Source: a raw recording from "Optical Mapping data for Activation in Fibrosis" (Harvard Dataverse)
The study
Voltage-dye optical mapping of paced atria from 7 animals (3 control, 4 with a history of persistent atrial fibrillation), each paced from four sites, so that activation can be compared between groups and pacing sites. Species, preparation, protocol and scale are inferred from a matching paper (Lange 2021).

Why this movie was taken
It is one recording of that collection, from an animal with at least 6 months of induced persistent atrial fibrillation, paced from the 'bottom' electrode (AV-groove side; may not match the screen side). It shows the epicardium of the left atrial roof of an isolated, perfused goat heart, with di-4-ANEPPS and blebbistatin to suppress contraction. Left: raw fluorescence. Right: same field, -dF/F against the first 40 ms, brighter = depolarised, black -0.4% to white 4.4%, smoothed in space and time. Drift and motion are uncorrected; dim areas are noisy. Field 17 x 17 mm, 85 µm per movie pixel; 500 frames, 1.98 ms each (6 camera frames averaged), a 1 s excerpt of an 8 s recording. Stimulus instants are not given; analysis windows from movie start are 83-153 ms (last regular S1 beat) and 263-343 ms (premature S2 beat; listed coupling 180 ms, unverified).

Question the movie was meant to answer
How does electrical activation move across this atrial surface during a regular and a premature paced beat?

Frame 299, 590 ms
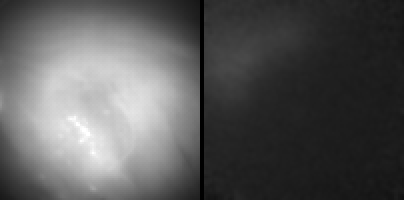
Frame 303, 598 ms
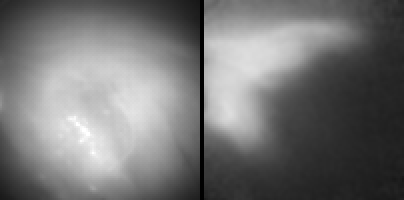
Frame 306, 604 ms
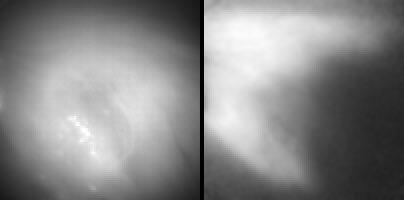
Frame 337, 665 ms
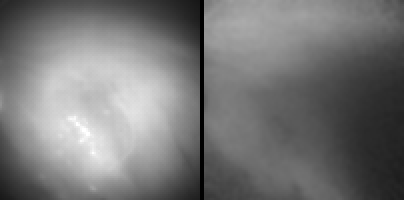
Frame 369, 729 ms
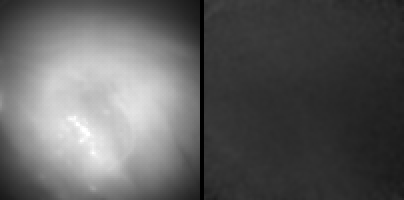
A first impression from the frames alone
After S2, roughly 200 ms beats appear from a new side, and their entry moves outward from beat to beat. Seen: S1 and S2 enter at the band's foot. Beat three first shows across the limb root and upper band, beat four along the outer margin and corner, and beat five along that margin and corner again. Onsets near 588, 784 and 980 ms are almost regular, and too close for the listed 500-600 ms train. Inference: a focus outside the field, a wider circuit with a changing exit, or unlisted pacing from another site. The outward shift could reflect a moving source or a changing transmural path. Extra beats also follow S2 in control hearts of the dataset, so this is not evidence of AF remodelling.

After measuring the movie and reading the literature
Steady 200 ms beats after S2, one re-routing
After one early paced beat, this goat atrium fired at least three more beats about 200 ms apart that entered from a different side; the entry point changed once, between the first and second of them, while most of the visible tissue kept the same interval.

What cannot be settled comes first: there is no stimulus trace, no wider or endocardial map, and beat 5 is cut off after ~8 ms. The cause of these beats is therefore inferred; only their timing and entry are seen, in one animal.

Pacing from the AV-groove electrode makes S1 and the premature S2 cross the field the same way, bottom to top (r 0.99). The sheet recovers and stays nearly quiet for about 100 ms. Beat 3 then appears at 586-588 ms at the upper left and reaches the old entry point last. Beats 4 and 5 appear first along the top margin and corner. The action potentials of beats 3 and 4 are full-sized with ordinary duration, so this is real excitation, not drift or glare.

The first reader's trend needs correcting: entry changes in one of two transitions. Beat 5's foot matches beat 4 (r 0.99), not beat 3 (0.78). From beat 3 to beat 4, 62% of 7,702 measurable pixels keep 200+-1.5 ms, while the top eight rows return after about 193 ms. From beat 4 to beat 5, all seven boxes tested give 200.2-201.0 ms. So the margin moved ahead once and stayed ahead. One measurement weakens this: by maximum slope the top rows average 197 ms and only the corner end is clearly short, so part of the shift is an earlier foot, perhaps from a deeper front. Six-frame averaging and 1.4 ms smoothing act alike on every beat and cannot make a 7 ms shift in one place; dim margin tissue and the excerpt's end are the real weaknesses.

I infer a regular driver outside or under the field with one change of route. Each crossing takes ~15 of 200 ms, so no circuit is in view. Focus or hidden re-entry stays open, and so does a source that moved once.

Three of five other movies, including both controls, have extra beats after S2; two AF movies have none. The only other movie with two extra beats, a control, also changes entry, but at unequal intervals. This is not evidence of AF remodelling.

The strongest rival is unlisted pacing at a round 200 ms. The published protocol and beat 3's off-centre entry speak against it. Beat 3 alone could be intrinsic, and its ~300 ms delay after S2 is unexplained.

The nearest paper, PMC8496790, analyses S1 and S2 only, says S2 sometimes induced AF, and excludes a beat that 'appeared from the top first', very probably in this animal. Breakthroughs fed by a remote source are an established idea. My searches, limited to open abstracts, found no such re-routing map. It is a modest new example of a known kind.

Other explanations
1. Unlisted pacing from another lead: about 0.17. For: round 200 ms interval; a lead sat at the top edge. Against: the protocol is 9 S1 and one S2 from one wire set; beat 3's earliest site is not mid-edge, where leads were placed; entry changes; extra beats in other movies fall at other intervals (147, 192, ~211, ~323 ms). Cannot be tested without the stimulus channel.
2. Beat 3 an intrinsic (sinus) beat, then a separate run: about 0.15. For: 476-510 ms after S1, ~300 ms after S2, quiet field before it, entry from the upper side. Against: needs an interpolated S2; beats 4 and 5 are too close for sinus; the 3 to 4 interval equals 4 to 5 over most of the sheet.
3. Re-entry within the mapped sheet: <0.03; field quiet before beat 3 and crossed in ~15 ms.
4. Motion, glare or display artefact as the source of the beats: <0.02. The top-left glare line brightens slightly, but upstrokes and amplitudes there match S1.
5. For the margin shift only: changed upstroke shape in dim tissue (subsurface or scattered light from a deeper front) rather than earlier surface activation: about 0.2. For: shift smaller at maximum slope. Against: present at four thresholds, and the corner end stays at 192 ms by maximum slope.

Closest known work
Nearest, PMC8496790 (opened; matching source paper): same hearts and protocol; mentions S2-induced AF and a spontaneous beat entering from the top; does not analyse beats after S2. Left as new: interval and entry maps of the beats after S2, with one re-routing at a steady interval, in one animal.
PMC13678072 (opened at passages; AF hypothesis/review): surface focal waves are mostly short-lasting breakthroughs and can be fed by a remote steady source; same idea, no post-S2 timing map.
PMC7047215 (opened at passages; simulation plus human mapping, cites goat work): epicardial breakthrough ~5 ms after the endocardium; a possible mechanism for a changing transmural path; not initiation, not ex vivo goat.
PMC12980472 (opened at passages; human Bachmann's-bundle tachycardias, mean cycle 290 ms): a possible route on the aortic side; patients after ablation.
PMC11969084 (abstract only): human roof-dependent re-entry breaking into Bachmann's bundle.
PMC9390318, PMC7074567 (abstracts only): premature atrial beats and endo-epicardial asynchrony; no following run.

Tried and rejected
Progressive outward shift: rejected, beat 5 repeats beat 4. Single interior breakthrough in beat 3: not supported, 10% onset flat at 588.1-588.3 ms from the left edge to column ~25. Re-entry in view: rejected. Glare artefact: rejected. AF-specific phenomenon: rejected, both opened controls have extra beats and 2 of 3 opened AF animals have none. Faster crossing as a remodelling sign: not claimed; fibre direction or subsurface arrival could do it. A persisting second early patch in beat 4 (rows 44-50 earlier than 36-42 by 0.7 ms at 50%, 0.3 at 20%; absent in the 10% map): too small beside the 2 ms frame to lean on. Early 'TR corner' time in a check: edge noise. Slope-peak lists in a check include noise and repolarisation and were not used as beat counts.

